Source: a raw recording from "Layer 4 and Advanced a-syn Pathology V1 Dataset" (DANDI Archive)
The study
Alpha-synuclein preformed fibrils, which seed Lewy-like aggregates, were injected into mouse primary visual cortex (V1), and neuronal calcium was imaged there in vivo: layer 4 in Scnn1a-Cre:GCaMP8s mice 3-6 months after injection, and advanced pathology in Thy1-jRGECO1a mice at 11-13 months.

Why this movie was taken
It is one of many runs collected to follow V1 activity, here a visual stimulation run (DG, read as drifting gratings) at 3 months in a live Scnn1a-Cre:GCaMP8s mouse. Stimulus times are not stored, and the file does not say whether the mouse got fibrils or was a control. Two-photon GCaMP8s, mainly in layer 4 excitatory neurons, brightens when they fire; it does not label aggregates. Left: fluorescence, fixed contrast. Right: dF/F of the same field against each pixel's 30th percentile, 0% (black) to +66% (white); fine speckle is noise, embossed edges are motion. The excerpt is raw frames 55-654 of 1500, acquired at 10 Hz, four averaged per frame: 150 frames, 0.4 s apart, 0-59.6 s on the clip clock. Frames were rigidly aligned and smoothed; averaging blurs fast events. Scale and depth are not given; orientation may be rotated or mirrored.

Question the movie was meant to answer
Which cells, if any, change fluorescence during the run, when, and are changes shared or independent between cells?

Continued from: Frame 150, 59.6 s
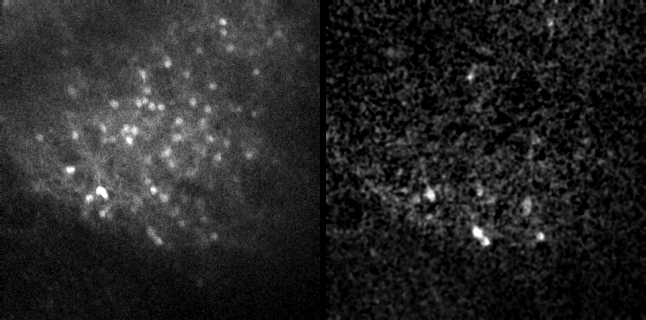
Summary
Layer 4 excitatory neurons relay thalamic input within V1. Spiking admits calcium, which brightens GCaMP8s until the calcium is cleared, so dF/F reports recent firing. Over 59.6 s, activity was sparse and the active set kept changing: of 126 somata detected, 41 stood clearly above their surroundings at some time, but typically only about two at once. Some neurons had long bouts, including the far-side cell (13.6 to about 17 s) and a central cell (about 26 to 48 s, in repeated bouts). Others were briefer, such as the far-edge cell that peaked around 13 s and had lost more than half its signal by 14.4 s. Two distant neurons were bright together at 24.0 s, but one tapered off while the other stayed strong past 27 s. By 59.6 s the active set was mostly new, led by an adjoining lower-border pair. A diffuse signal repeatedly rose and fell suddenly, by about 7-12%, at 8.0, 12.0, 16.0, 28.0, 36.0, 44.0 and 56.0 s, all multiples of 4 s.

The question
Partly answered. Many scattered somata brighten at different times, most clearly the far-edge cell (12.4 s), the opposite-flank pair (24.0 s), the central cell (30-44 s) and the upper-edge and lower-flank cells (58.0 s). Somatic changes are mostly independent: after subtracting each cell's surroundings, active cells correlate only weakly (mean about 0.05), whereas the surroundings share most of their variation (about 0.8). The shared component has a 4 s rhythm. The same rhythm leads in another grating run of this mouse and in grating runs of two other mice, but not in this mouse's spontaneous run. It is therefore probably paced by the visual stimulus, not by chance light or focal changes. In other work, V1 neuropil follows gratings more reliably than neighbouring somata (PMC5519560). About 29 somata also carry the rhythm, so some firing is probably evoked, though stimulus onset and orientation are unknown. Drops scale with local brightness, which argues against stray screen light. Small paced movements cannot be excluded. Any effect of fibrils cannot be judged.

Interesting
Some neurons are recruited repeatedly, at about the same point of the cycle. The upper-field soma peaks at 30.8, 38.8, 42.4 and 46.8 s, and the central cell's troughs follow 28, 32, 36 and 40 s. Such cells could be broadly tuned or respond to every stimulus onset. Confidence is moderate; stimulus-aligned traces and dark-screen runs would separate these.

Two touching upper-central somata take turns at 30.0-33.2 s. They may have different tuning or compete through local inhibition. Confidence is low, since the exchange is seen once and motion can move signal between touching cells. Motion-corrected traces could be tested against shuffled timing, then tuning mapped.

The brightest soma sits at the display ceiling in raw fluorescence with relatively modest dF/F, which motion confounds. It could have high indicator expression, persistently raised calcium or poor health. Confidence is high for the brightness, low for its cause. Repeated imaging, z-stacks, calcium-independent excitation and post-mortem phospho-synuclein staining could distinguish these.

